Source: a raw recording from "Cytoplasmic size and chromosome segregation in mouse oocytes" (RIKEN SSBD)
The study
The authors artificially halve or double the cytoplasm of mouse oocytes, film them alongside controls, and ask whether cytoplasmic size affects the spindle and the chromosomes in meiosis I.

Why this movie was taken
It is one of many recordings in that comparison and was not chosen for what it shows. Whether this oocyte is halved, doubled or control was not recorded, nor was its stage at the first frame. Left panel: confocal fluorescence, a maximum projection of 11 planes 4 µm apart, so depth is lost. Markers are not named in the archive: green (EGFP) is probably spindle microtubules and magenta (mCherry) probably chromosomes, both inferred. Right panel: transmitted light, middle plane only. The field is 53 µm wide (0.119 µm per pixel in the original data), so the whole cell may not fit. There are 200 frames about 5.03 min apart, 0 to 1000 min; 17 are missing and black. Whole-field jumps are probably microscope re-centring. Images are smoothed, with gamma 0.8 and one fixed contrast per channel; a weak channel may show mostly background. Bleaching is uncorrected.

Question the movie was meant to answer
How do the probable spindle and chromosome signals change in shape, arrangement and position over the recording, and do the chromosomes segregate within it?

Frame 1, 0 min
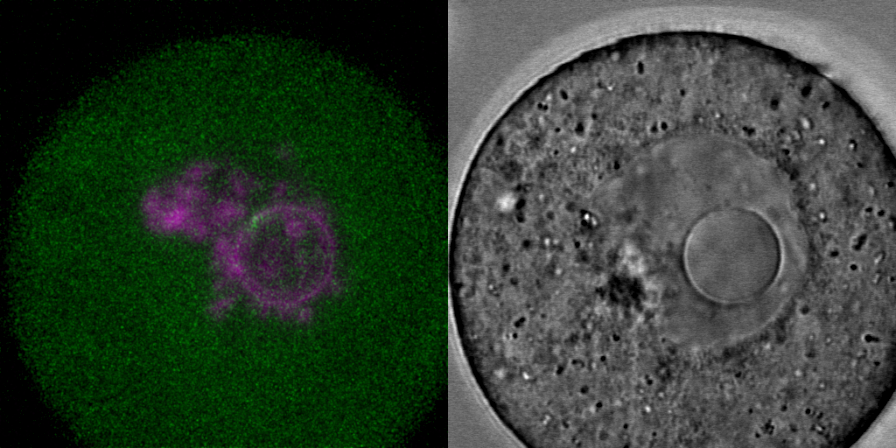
This is a mouse oocyte, a cell that arrests for a long time in prophase of meiosis I with its chromosomes inside a large nucleus, the germinal vesicle. In other mouse oocytes, resumption of meiosis dissolves this envelope. Microtubules nucleated by many acentriolar organizing centres then gather the bivalents into a barrel-shaped spindle, which moves to the cortex over several hours and expels half the homologues into a small polar body. The experiment asks whether cytoplasmic volume, which sets the supply and dilution of spindle and checkpoint components, alters this process. The visible arc of the cell suggests a diameter near 55 µm, small for a mouse oocyte, so it may be a halved one, though that is a guess.

The oocyte is still at the germinal vesicle stage, or just leaving it. A smooth, organelle-free nucleus holds one intact nucleolus about 11 µm across, and the probable chromatin rims it, as in fully grown oocytes, with more clumped toward the opposite side of the nucleus. The nuclear edge is crisp beside the nucleolus but ragged on the far side, so breakdown may be starting. No spindle exists: the probable microtubule marker is diffuse, apart from one faint focus beside the nucleolus, possibly an organizing centre.

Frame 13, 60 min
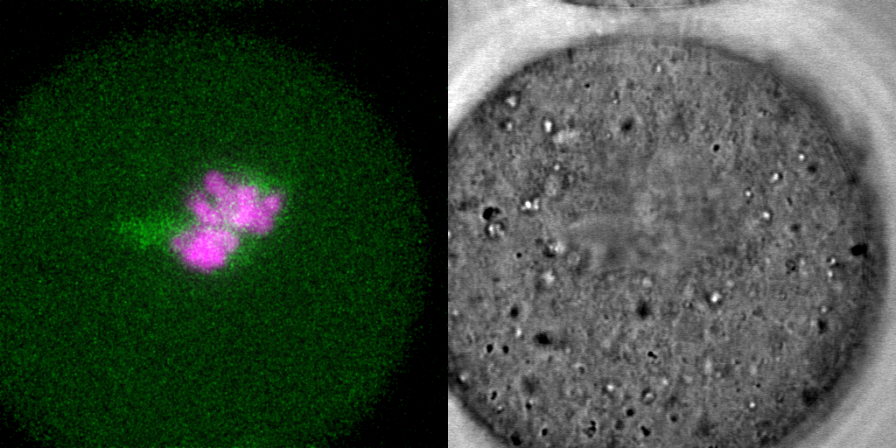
The oocyte has resumed meiosis and begun building a spindle. The nucleus and its nucleolus are intact at 20 min. By 25 min the nucleolus is gone and only a pale, borderless patch remains, so germinal vesicle breakdown falls in that interval. Cdk1-cyclin B probably drives it, by phosphorylating lamins and nuclear pores and dismantling the nucleolus. The nuclear border was smooth nearly all round at 10 min, so the ragged edge I noted at 0 min was probably not early breakdown.

The probable chromosomes lose the ring around the nucleolus, compact into brighter clumps, and draw together from about 21 µm across at 25 min to about 14 µm now. The early microtubule focus brightens beside or over the nucleus until 20 min, then is no longer distinct. From 45 min probable microtubules reappear as a small arm near the chromosomes, and from 50 min they also build up around them, with the arm reaching several micrometres into the cytoplasm. Ran-GTP around chromatin and organizing centres probably promote this growth. The array is still lopsided, with no clear bipolar axis or metaphase plate.

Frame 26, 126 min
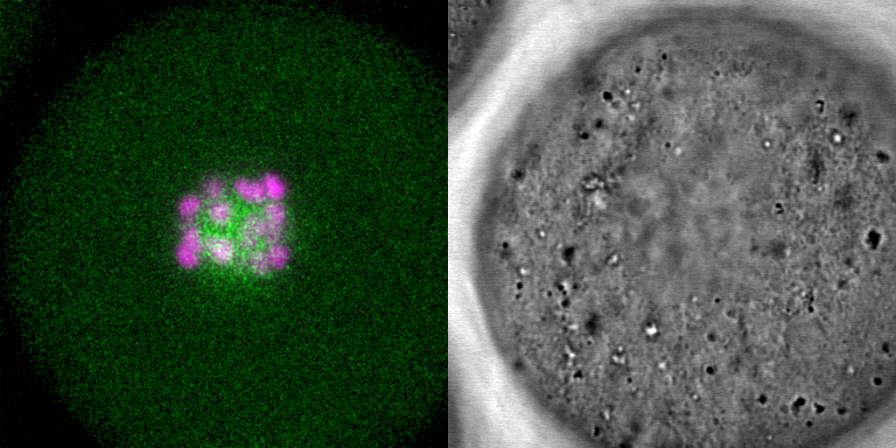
The oocyte is turning its chromosome cluster inside out around a growing ball of microtubules, an early prometaphase arrangement. Up to 80 min the probable chromosomes form a dense mass, with microtubules mainly along one side. The lateral microtubule arm weakens by 80 min and is gone by 90 min, probably drawn into the main array or depolymerized. From about 85 min separate clumps emerge, and by 126 min about a dozen lie mostly around a microtubule-rich interior. These are probably condensed bivalents, some overlapping, since a mouse oocyte has 20.

The group compacts to about 12 µm at 70 min, opens to about 17 µm along its length at 95 min, and settles near 12–15 µm, so the bivalents are rearranging rather than scattering. In other mouse oocytes chromosomes move along the surface of a round, still apolar microtubule mass toward the rim of the future equator, forming a prometaphase belt (PMC12457643). This may be that belt, but the projection cannot separate a ring from a shell. No distinct poles or metaphase plate are visible. The spindle moves in-plane from about 6 µm off the cell centre at 60–75 min to 2–3 µm by 106–121 min, so it is being centred rather than sent to the cortex.

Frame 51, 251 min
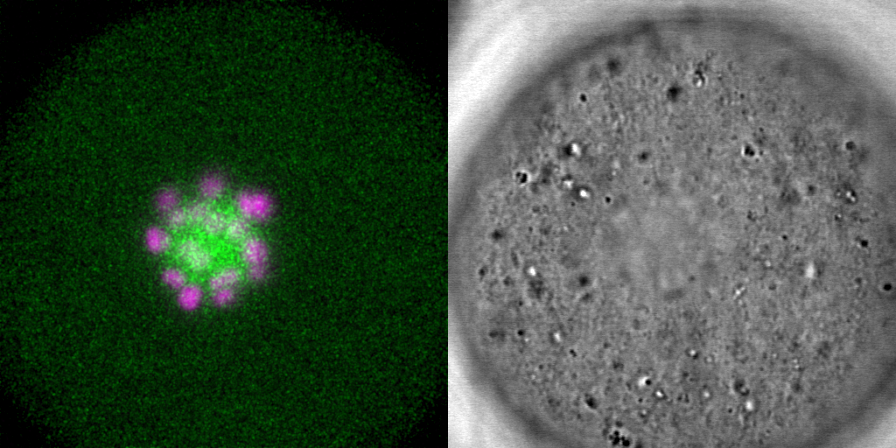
The oocyte remains in prometaphase, with the probable bivalents held around a microtubule mass that becomes round and denser rather than much wider. It stays about 12 µm across, nearly circular from about 136 min, while its marker brightens until about 180 min. The chromosome group widens with it, from a mean of about 13 µm to about 15.5 µm by 180–196 min, with separated clumps lining its rim. It then largely holds this form, with a few clumps still crossing the interior, most clearly at 231 min. Microtubules are probably still being added to the mass, while chromokinesins on the arms probably push the bivalents out to its surface.

The persistent rim strengthens the case for a prometaphase belt, perhaps viewed nearly along the spindle axis. An end-on view would hide the poles, so a bipolar spindle could already exist. A still-apolar ball with chromosomes over its surface would also explain the interior clumps. Nearly four hours after germinal vesicle breakdown, homologues show no separation. The spindle also shows no clear in-plane move toward the cortex, although movement in depth would be missed.

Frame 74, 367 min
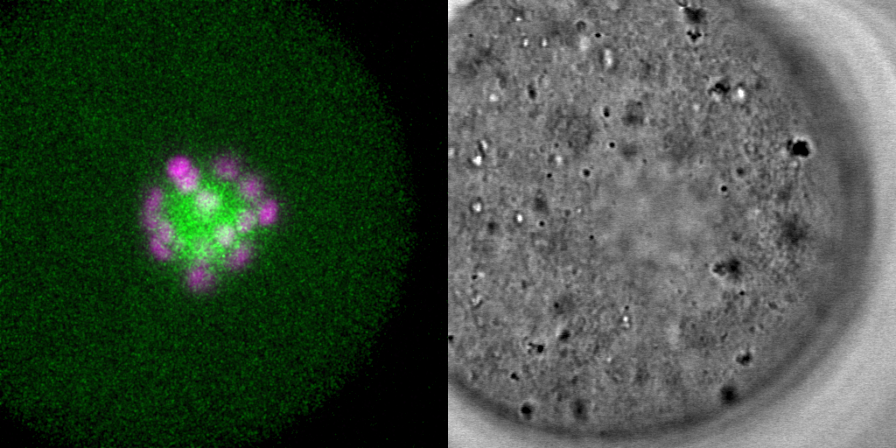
The oocyte is holding its bivalents on the spindle without dividing, while the whole assembly drifts slowly off-centre. The group stays about 15–16 µm across. Clumps line the rim and several cross the microtubule-rich interior, clearest at 347 min. They change spacing between frames, so the bivalents, or the whole spindle, still shift or turn slightly, but no two chromosome groups part. Homologues therefore remain joined about 5.7 h after germinal vesicle breakdown, presumably by cohesin with the anaphase-promoting complex still restrained.

This stable disc fits a metaphase or late prometaphase plate seen along its axis, where interior clumps are expected too. An apolar ball remains possible.

The nearest visible cortex lies roughly 28 µm from the spindle centre at first and 24 µm now, closing gradually. This may be the start of migration, which in other mouse oocytes depends on formin-2 and actin. The shift is small, and cell shape or position could contribute. No polar body is visible.

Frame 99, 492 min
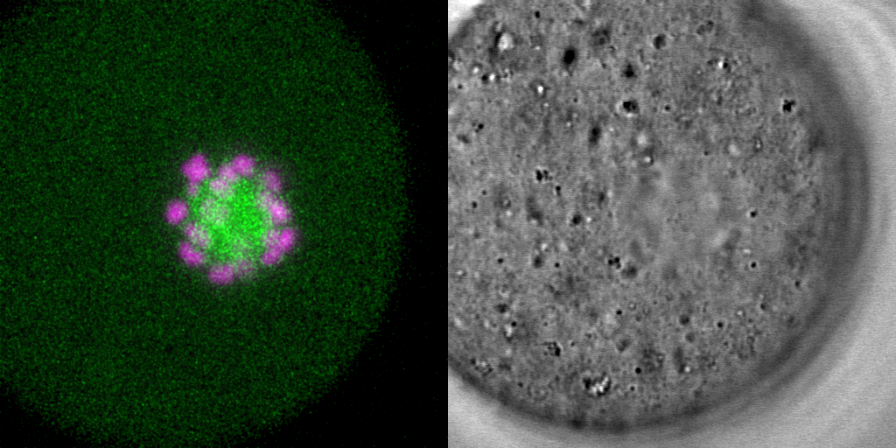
The oocyte still holds its bivalents on the spindle without anaphase, now about 7.8 h after germinal vesicle breakdown. The chromosome group stays near 16 µm across, and roughly 15 clumps can be made out at 387 min, most lining the microtubule mass. Interior clumps change place: several cross the middle at 387–407 min, but by 492 min they lie mainly to one side, leaving a chromosome-poor, microtubule-rich patch. The bivalents are probably still oscillating or the spindle tilting, so one settled plate seen exactly end-on is less certain, and an apolar ball remains possible.

No paired groups separate, so cohesin probably still joins the homologues. In other mouse oocytes anaphase I often begins about 7–10 h after breakdown, so this wait alone does not show an arrest.

The spindle centre fluctuates about 22–24 µm from the nearest visible cortex, reaching about 21 µm at the end. Migration, if under way, is slow, and no polar body is visible.

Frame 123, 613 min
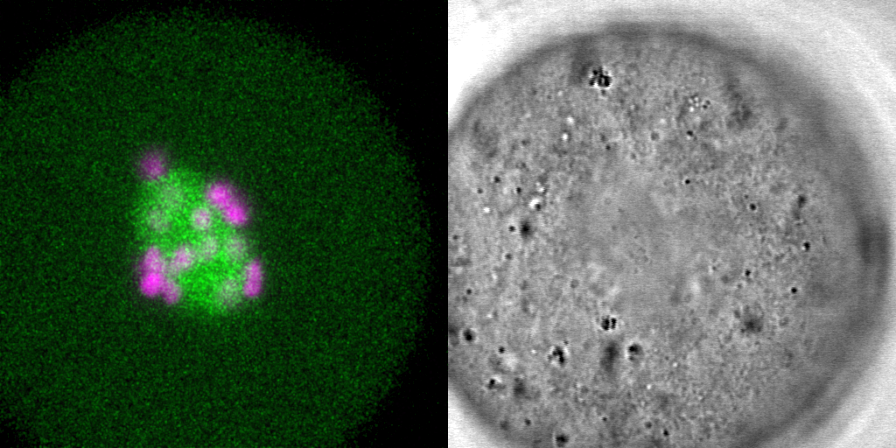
The oocyte's spindle changes from a round to an elongated form after a long wait with little change. Until about 598 min the probable bivalents still ring a microtubule ball roughly 13 by 12 µm, shifting slightly. The body is about 15 µm long at 608 min and by 613 min is tapered, about 18 by 11 µm, so most of the change takes only about 10 minutes. Either motors have stretched it into a bipolar array, as kinesin-5 does to the spherical spindle in other mouse oocytes (PMC12457643), or the spindle or whole oocyte has turned, exposing a side view of an axis previously in depth. The abruptness and the nearly unchanged width fit turning, but do not exclude stretching.

Chromosomes are scattered along this body: one sits beyond its narrower end, a two-lobed clump lies on one flank, others gather near the broader end and several cross the middle. This weakens my metaphase-plate reading and suggests poor alignment. The two-lobed clump could be a stretched bivalent or two neighbours, and without two clear groups anaphase is not established.

The spindle came within about 20 µm of the nearest visible cortex at 513 min but now lies about 26 µm from it, near the cell centre, so the earlier approach was not sustained migration. No polar body is visible.

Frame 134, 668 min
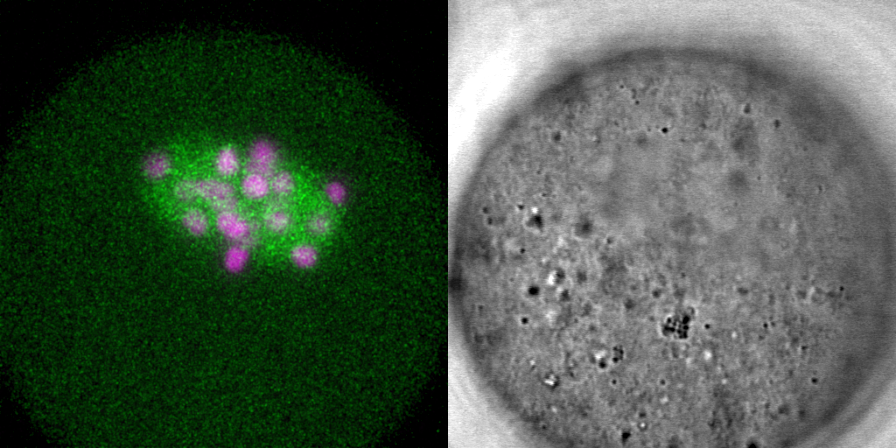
The oocyte now has an elongated spindle, but its probable bivalents remain badly aligned and no anaphase follows, about 10.7 h after germinal vesicle breakdown. The microtubule body lengthens from about 18 µm to about 25 µm by 628 min, holds that until about 648 min, then measures about 23 µm. Either motor-driven sliding stretches it, or its axis tips further into view and later slightly out again. Its axis also turns by about 40°, perhaps with the whole oocyte.

About 15 clumps spread along the spindle by 668 min instead of forming an equatorial plate. At 633–648 min, one small group sits at one end, separated by a chromosome-poor stretch. By 668 min only one clump remains visible there, so these were probably misaligned bivalents rather than a segregating set. Unstable kinetochore attachments and continued checkpoint signalling could explain the delay.

The spindle centre now lies about 19 µm from the nearest visible cortex, its long side facing it, and was already that close by 643 min. This could be migration or oocyte rotation; no polar body is visible.

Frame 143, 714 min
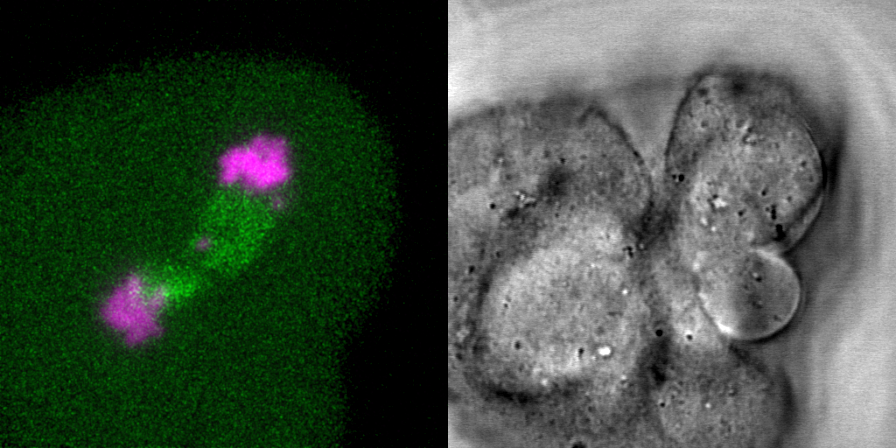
The oocyte enters anaphase I at about 688–698 min, about 11 h after germinal vesicle breakdown, although its bivalents formed no plate in the preceding 80 min of elongated spindle. Before this the spindle axis turns by roughly another 60° and the spindle returns to about 4 µm from the cell centre. At 693 min clumps still lie along the whole spindle, some at its ends, but they look smaller and more numerous, so some homologues may already be parting. Five minutes later two groups stand about 19 µm apart, and about 24 µm by 704 min. The anaphase-promoting complex has probably released separase to cut arm cohesin. In other mouse oocytes meiosis I is not blocked by a few misaligned bivalents (PMC3898714), so the checkpoint may have tolerated them here. Antiparallel sliding probably adds spindle elongation, leaving a microtubule midzone between the groups.

At least two chromosome bodies trail in the midzone at 704 min. By 714 min the groups have compacted, but one body remains between them and another small one hangs beside one group. Segregation is therefore under way but imperfect; chromosome number per group is unreadable.

Cortical constriction is visible by 698 min, between large lobes. By 714 min a deep cleft lines up with a pinched midzone, but extra lobes and a chromosome-free bleb suggest disordered contractility. The central spindle probably directs this large division; the cortical approach I noted was not sustained. Completed cytokinesis is not established.

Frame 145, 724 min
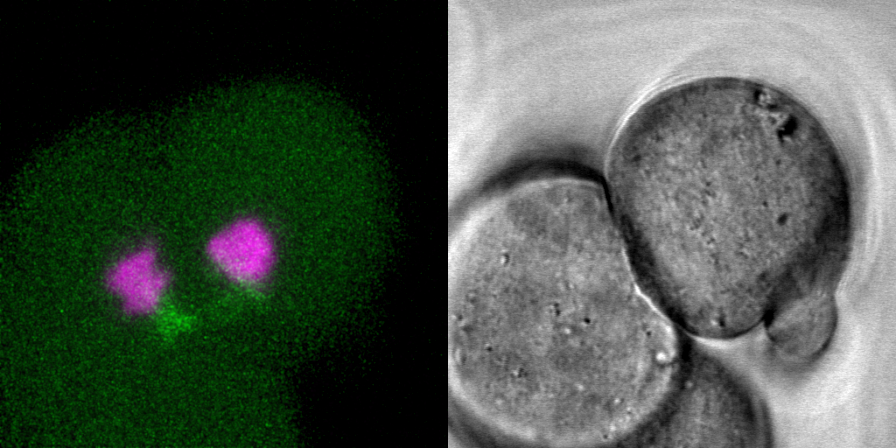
The oocyte is completing, or nearly completing, a large-scale cleavage in place of normal polar-body extrusion. By 724 min a sharp boundary lies between two rounded lobes, each roughly 30 µm across in the focal plane and holding one probable chromosome group. The probable cytoplasmic marker shows that one of them continues well beyond its in-focus outline, to at least 38 µm, so the division may be unequal. The actomyosin ring has probably closed most of the way, and cortical tension is rounding the lobes.

The groups come closer as this happens, from about 22 µm apart to 16 and then 13 µm. Lobe rounding probably draws them toward the cleavage plane, or the axis tips into depth; with the boundary between them, this is not a reversal of segregation. The microtubule midzone bows at 719 min, then shrinks to one focus and a faint arc, probably a compacting midbody bridge, so abscission is unproven.

Two small chromosome bodies remain apart from the main groups at 719 min and are indistinct by 724 min, so they have probably joined the groups or are hidden. The side bleb shrinks, but another bulge persists beside the larger lobe, perhaps part of its out-of-plane bulk.

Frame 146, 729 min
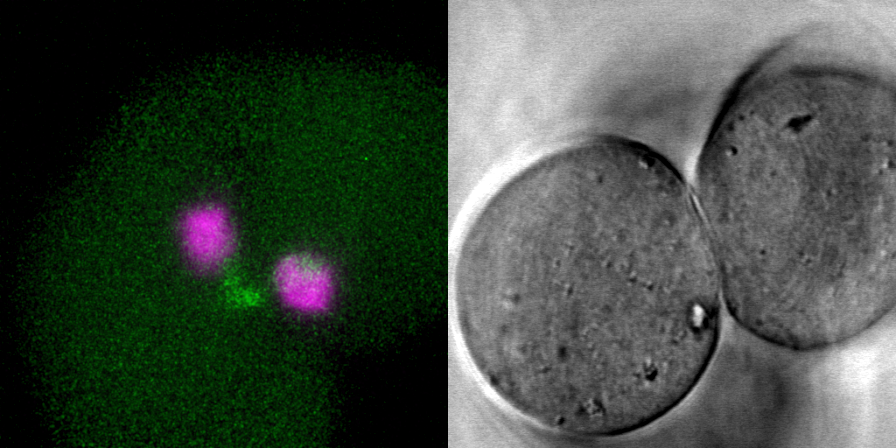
The oocyte has all but finished splitting into two cells in this focal plane, with one chromosome group in each. Both in-focus sections are now smooth and round, roughly 31–35 µm across. The boundary between them resolves in part into two membranes with a thin gap, so the furrow has probably passed through most of this plane. Cortical tension is probably still rounding each half.

The chromosome groups stop approaching and stay about 13 µm apart, on opposite sides of the boundary. Their axis turns by about 40°, more than the boundary does, so they probably swing within the relaxing lobes as well as turning with the whole pair.

The midzone microtubules persist as one short body beside the boundary, and the faint arc near the other group is gone. This fits a shrinking midbody remnant, but abscission remains unproven. Trailing chromosome bodies are still not distinct. The probable cytoplasmic marker extends well beyond the in-focus sections, so much of the cytoplasm lies out of plane and the sections do not give the true sizes.

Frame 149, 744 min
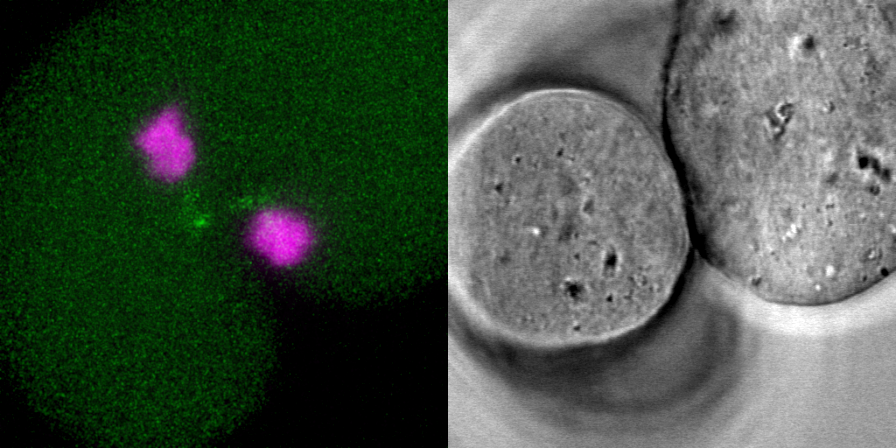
The two halves of the divided oocyte are clearing away the last of the anaphase spindle between them, and their chromosome groups are moving apart again, from about 13 µm at 729 min to 14 µm at 734 min and 17 µm now. Each group stays on its own side of the boundary. Relaxation of the halves or a tilt of the pair could explain this better than renewed spindle elongation, because the linking microtubules are shrinking.

The short midzone body persists at 734 min, then dwindles to two small foci by 744 min, one in each half near the boundary. These may be remnants of a thinning or broken bridge, so abscission is plausible but unproven. Both groups stay compact, with no sign of nuclear re-formation, as expected when oocytes pass from meiosis I to II without interphase.

The in-focus section of one half shrinks to about 30 µm while its neighbour's grows, probably through rotation or a depth shift, so the relative volumes of the halves still cannot be read from these sections.

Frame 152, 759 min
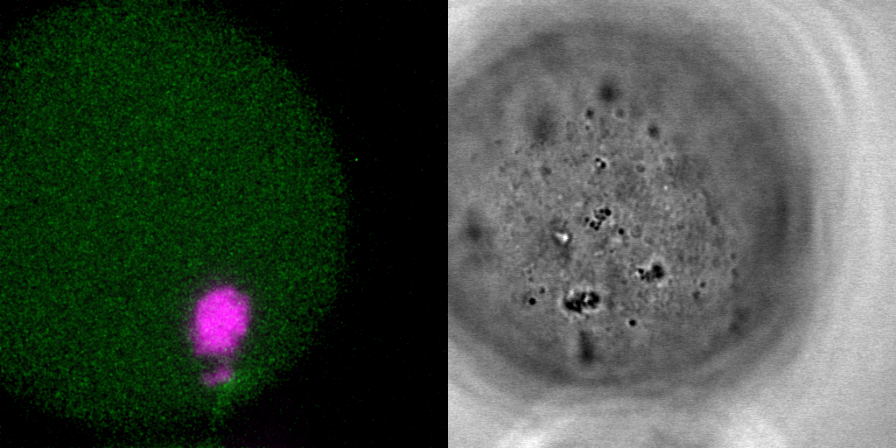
The divided oocyte still has microtubules linking its chromosome groups, which weakens the case for abscission. At 749 min the two foci appear joined in a bent strand reaching from one group toward the other, and at 754 min a faint tuft still lies between them. The linking bundle was therefore probably dim or tilted at 744 min rather than broken. The groups lie about 13 µm apart again at 749 min, so their earlier parting was probably rotation or tilt rather than renewed separation.

By 759 min only one half's group is in view because the field has shifted. A small chromosome body now sits about 6–7 µm from its centre, on the side facing its sister and next to the microtubules. This is probably one of the trailing chromosomes, until now hidden against the main mass, though a newly detached one is possible.

The outline of this half in the projection fits a circle about 50 µm across, not much smaller than the undivided oocyte, so it probably holds most of the cytoplasm. The chromosomes stay condensed, with no nucleus forming.

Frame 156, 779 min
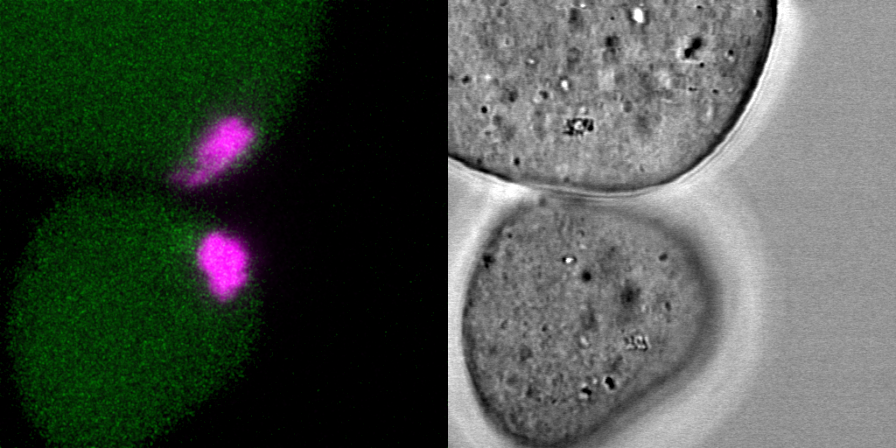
The divided oocyte keeps its two chromosome groups condensed and in separate, clearly unequal halves, while the trailing chromosome merges visually with its own group. At 764 min the two halves measure about 50 and 30 µm across, so the larger holds roughly five times the volume. The small body seen at 759 min becomes the end of a tail by 764 min. By 779 min, group and tail form one tapered mass about 11–12 µm long, reaching the cortex of the larger half that faces the sister. Residual microtubules or motors may be drawing the laggard in, but rotation could also line them up.

At 764 min a faint microtubule strand still runs from the tail toward the sister half. By 774 min it is no longer distinct, and the two halves show separate membranes, touching over a short stretch. The bridge has probably disassembled or turned out of view, so abscission remains unproven.

The groups lie about 21, 16 and then 14 µm apart, probably because the halves roll against each other. A diffuse microtubule haze beside the smaller half's group may mark early meiosis II spindle assembly, but no bipolar spindle is visible. That half is now angular rather than round, so its cortex is probably deforming.

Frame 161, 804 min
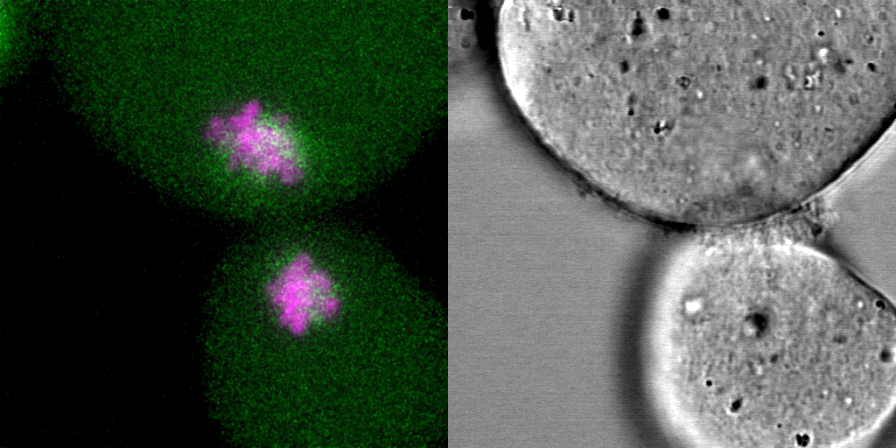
Both halves of the divided oocyte are entering meiosis II, each assembling a new microtubule array around its own chromosomes without forming a nucleus. By 789 min the smaller half's compact group loosens, and microtubules flank one edge of the larger half's group. By 799–804 min microtubules mingle with both groups, and individual clumps protrude from irregular masses about 13 and 9 µm across. Rising Cdk1 activity and Ran-GTP around chromatin probably drive this, while new microtubule contacts pull chromosomes apart within each group. The near-synchronous start suggests both halves inherited enough cell-cycle and spindle components, unlike a small polar body.

The trailing chromosome's tail is still visible at 789 min, then is lost among the spreading clumps, so it has probably been incorporated.

The groups go from about 11 µm apart at 789 min to 19 µm at 804 min. This is probably rolling of the halves or movement away from the shared boundary rather than renewed segregation, since no microtubule bridge links them. Neither array is clearly bipolar, and no metaphase II plate is visible.

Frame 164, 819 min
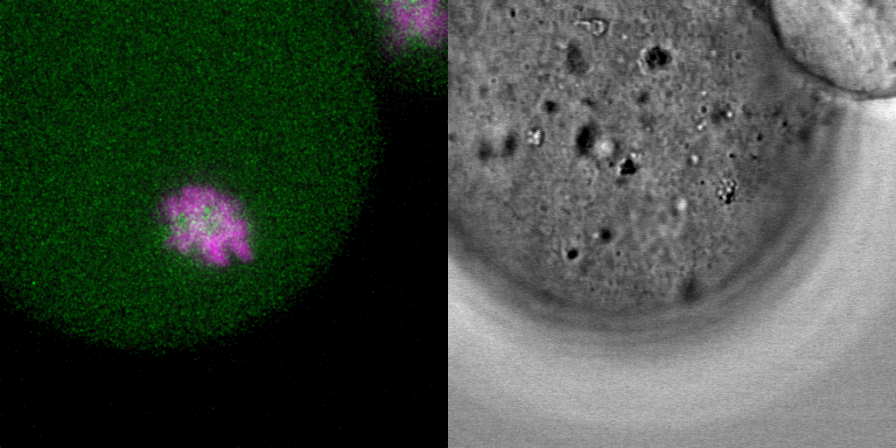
Each half of the divided oocyte is still in early meiosis II, and in the larger half the microtubules are concentrating at the centre of the chromosome mass. At 809 min this half's group is still an irregular mass about 12 µm long with microtubules mixed in. By 819 min it is a rounder cluster about 11 by 9 µm. Microtubules are densest in its middle, and clumps mark much of its rim with a few protruding at one side, though chromosomes still overlie the interior. This resembles the early prometaphase arrangement of meiosis I, so chromokinesins are probably again beginning to push chromosomes to the surface of a growing spindle, though a changed view could contribute. No poles, plate or nucleus is visible.

The two groups lie about 14 µm apart at 809 min and 35 µm at 819 min. The smaller half is defocused at 809 min, then sharp at a new relative position, so the halves are probably rolling around each other rather than segregating further. The larger half is about 51 µm across and remains round.

